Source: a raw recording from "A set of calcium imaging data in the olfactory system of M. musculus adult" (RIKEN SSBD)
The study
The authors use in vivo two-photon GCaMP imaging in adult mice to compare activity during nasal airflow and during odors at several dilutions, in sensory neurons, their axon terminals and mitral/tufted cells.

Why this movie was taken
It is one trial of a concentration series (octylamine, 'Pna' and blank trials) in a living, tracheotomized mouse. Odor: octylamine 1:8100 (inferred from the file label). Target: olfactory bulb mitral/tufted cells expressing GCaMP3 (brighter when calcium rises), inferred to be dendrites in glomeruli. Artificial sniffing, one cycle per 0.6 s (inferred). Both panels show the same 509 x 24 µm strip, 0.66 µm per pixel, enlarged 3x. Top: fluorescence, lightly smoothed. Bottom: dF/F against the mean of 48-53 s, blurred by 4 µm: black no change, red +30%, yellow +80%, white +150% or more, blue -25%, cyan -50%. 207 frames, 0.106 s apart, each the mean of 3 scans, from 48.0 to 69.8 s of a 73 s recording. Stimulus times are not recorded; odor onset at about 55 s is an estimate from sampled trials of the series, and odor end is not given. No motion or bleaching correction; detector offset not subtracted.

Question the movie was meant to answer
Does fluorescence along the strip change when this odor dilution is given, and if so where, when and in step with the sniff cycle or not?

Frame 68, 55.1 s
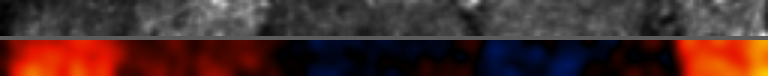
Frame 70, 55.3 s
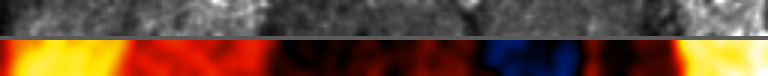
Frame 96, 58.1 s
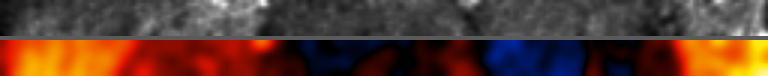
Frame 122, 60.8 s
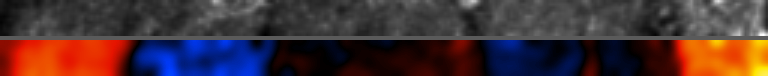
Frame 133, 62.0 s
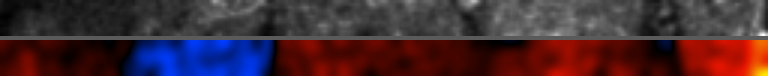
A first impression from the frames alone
One glomerulus goes through excitation, suppression with loss of its sniff beat, then above-baseline bursts. Seen: the tufts rise to about 60%, fall through baseline near 58.6 s while their neighbours are still excited, reach 20-24% below baseline by 60-62 s, and their sniff swing drops from about 16% to 4-5%. From 62.4 s highs climb to about 35% with a swing near 20%. Inference: losing both mean and beat suggests that the airflow-driven input itself is lost, for example by receptor adaptation, an odor that blocks the receptor, or presynaptic inhibition. The sequence of signs suggests at least two processes with different time constants. This glomerulus has the strongest airflow drive, which makes it a good place to ask whether an odor can cancel mechanical drive.

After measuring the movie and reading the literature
A weak odor briefly silences one glomerulus's airflow rhythm
In one trial in one mouse, a patch of olfactory bulb output-neuron dendrites was excited by a weak odor, then fell below rest and lost about three quarters of its sniff-locked rhythm while three of four other patches in view kept theirs, and recovered about a second after the odor apparently ended.

What cannot be tested comes first. No movie repeats this dilution, sensory axons were not imaged, and no drug or airflow-off trial was available. The finding is one glomerulus in one trial of one mouse, and its cause is open.

Glomeruli of the olfactory bulb can follow nasal airflow without odor. Here the bright glomerulus swings about 13% at the sniff rate before octylamine arrives. The odor excites it to +63%; the signal then decays, crosses rest at 58.8 s and settles 14-18% below rest, while the sniff swing falls to 3.5%. None of 344 overlapping control windows was that low. Three of four other domains kept beating, so airflow had not stopped; the fourth, mid2, was also suppressed and lost its beat. The observation is confirmed, with a smaller depth than the reader wrote.

About a second after the odor apparently ends the glomerulus recovers, then overshoots to +20-24% with an 18% swing. Relative to current brightness that swing is 14.8% against 13.4% at rest, so the 'bursts' are essentially the normal beat on a brighter level. The blank shares part of the early rise, not the later part.

The exact sequence did not recur in this glomerulus (0 of 4 other movies). Across 20 domain-by-odor-trial pairs, five were suppressed by more than 5%; four of those lost at least 70% of their beat, and one kept about half. None of the 15 others fell below half. So suppression and beat loss usually go together in this mouse, mostly without excitation beforehand.

The reader inferred that airflow-driven input is lost. That is possible, not shown: inhibition of the output dendrites, or of the external tufted cells that help drive them, would also remove both. A flat indicator response at low calcium is unlikely to be the main cause, because at the same mean the beat is 5-7% on the way down and 13-19% on the way up. That early fading fits waning phasic input, which counts somewhat against my preferred reading. Against adaptation, a 27-fold stronger odor left over 70% of the beat, though with one trial per dose and unknown order this is weak. I lean to inhibition within the bulb at about 42%, with adapted or blocked input together about as likely.

Biphasic, concentration-dependent responses under artificial inhalation are published (Moran et al., PMC8059884), and there suppression rarely coexisted with excitatory glutamate signals. What is left as new is a measured airflow rhythm switching off and on in one glomerulus. The probable source, Iwata et al. 2017, could not be read. Imaging sensory axons with repeats of each dilution would decide.

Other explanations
1) Reduced sensory input by adaptation, about 28%. For: gradual decay over 3 s, with the beat fading before the mean reaches rest; longer-lasting habituation at this level is peripheral (PMC4585128); odor and airflow share a receptor pathway (established knowledge). Against: 1:300 should adapt more but leaves 71-75% of the beat; recovery about 1 s here against minutes after 30 s exposure.
2) Odor blocking the receptor or acting as inverse agonist, about 12%. For: removes mean and beat together. Against: the same odor excites first; weaker effect at higher dose. A mislabelled or contaminated dilution is not excluded.
3) Presynaptic GABA-B inhibition, about 8%. Against: Moran et al. cite evidence that it sets gain rather than time course. Not tested here.
4) Indicator non-linearity at low calcium, about 4% as main cause. Against: at equal mean the beat is 5-7% falling and 13-19% rising. For: in the blank, mean and beat rise and fall together (rank correlation 0.87 and 0.92, overlapping windows), though at means of -5 and -9% about 75% of the beat remains.
5) Motion, focus, bleaching, blood flow or global airflow failure, about 3%: not supported by registration, three domains still beating, and the blank.
6) Other or unresolved, about 3%.
Rebound: the blank also rises at 62.5-64.6 s (+8% here, +7% in right), so part of the early rebound may be a valve or airflow change; by 64.8 s it is -3% in the blank against +23% here.

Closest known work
PMC8059884 (opened), Moran et al. 2021, nearest: artificial inhalation, glomerular glutamate and mitral/tufted calcium over repeated sniffs. Same: adapting, suppressive and biphasic glomerular responses (biphasic in 3.5%, 26/748, of glutamate glomerulus-odor pairs), changing with concentration. Left as new, in the passages read: a measured airflow-only beat that is lost during the suppressed phase and returns.
PMC4585128 (opened in passages): habituation of mitral/tufted glomeruli reflects peripheral adaptation; later pulses after 30 s odor, not the airflow beat.
PMC13116878 (opened in passages): airflow contributes to basal glomerular activity, which allows graded decreases to odor; no sniff-cycle analysis seen.
PMC7335155 (opened in passages): antagonism between odors in sensory neurons, not odor against airflow.
PMC3578271 (not opened; a check abstract): juxtaglomerular neurons; cited by PMC13116878 for inhibited glomeruli.
PMC6597857 (not opened; abstract only): inhalation-linked dynamics across bulb cell types.
Iwata et al. 2017 (not available): likely source.

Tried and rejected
Gray-panel percentages: inflated by display black level. Photobleaching, motion, focus, saturation: not supported. Global loss of sniff drive: 3 of 4 other domains still beat. Normal beat variability: 0 of 344 overlapping windows as low. Indicator non-linearity as sole cause: against it, matched-mean comparison. A shift of the beat to another frequency: the remaining swing still peaks near 1.7 Hz. 'Bursts stronger than baseline': mostly the baseline beat on a brighter mean. My first draft said neighbours in general kept their beat and that suppression with beat loss recurs in 4 of 4 odor trials; with a fixed -5% and 70% criterion it is 3 of 4 trials, and mid2 in the main movie also lost its beat. Phase changes during steep decay were not interpreted. The last search failed because the limit was reached.

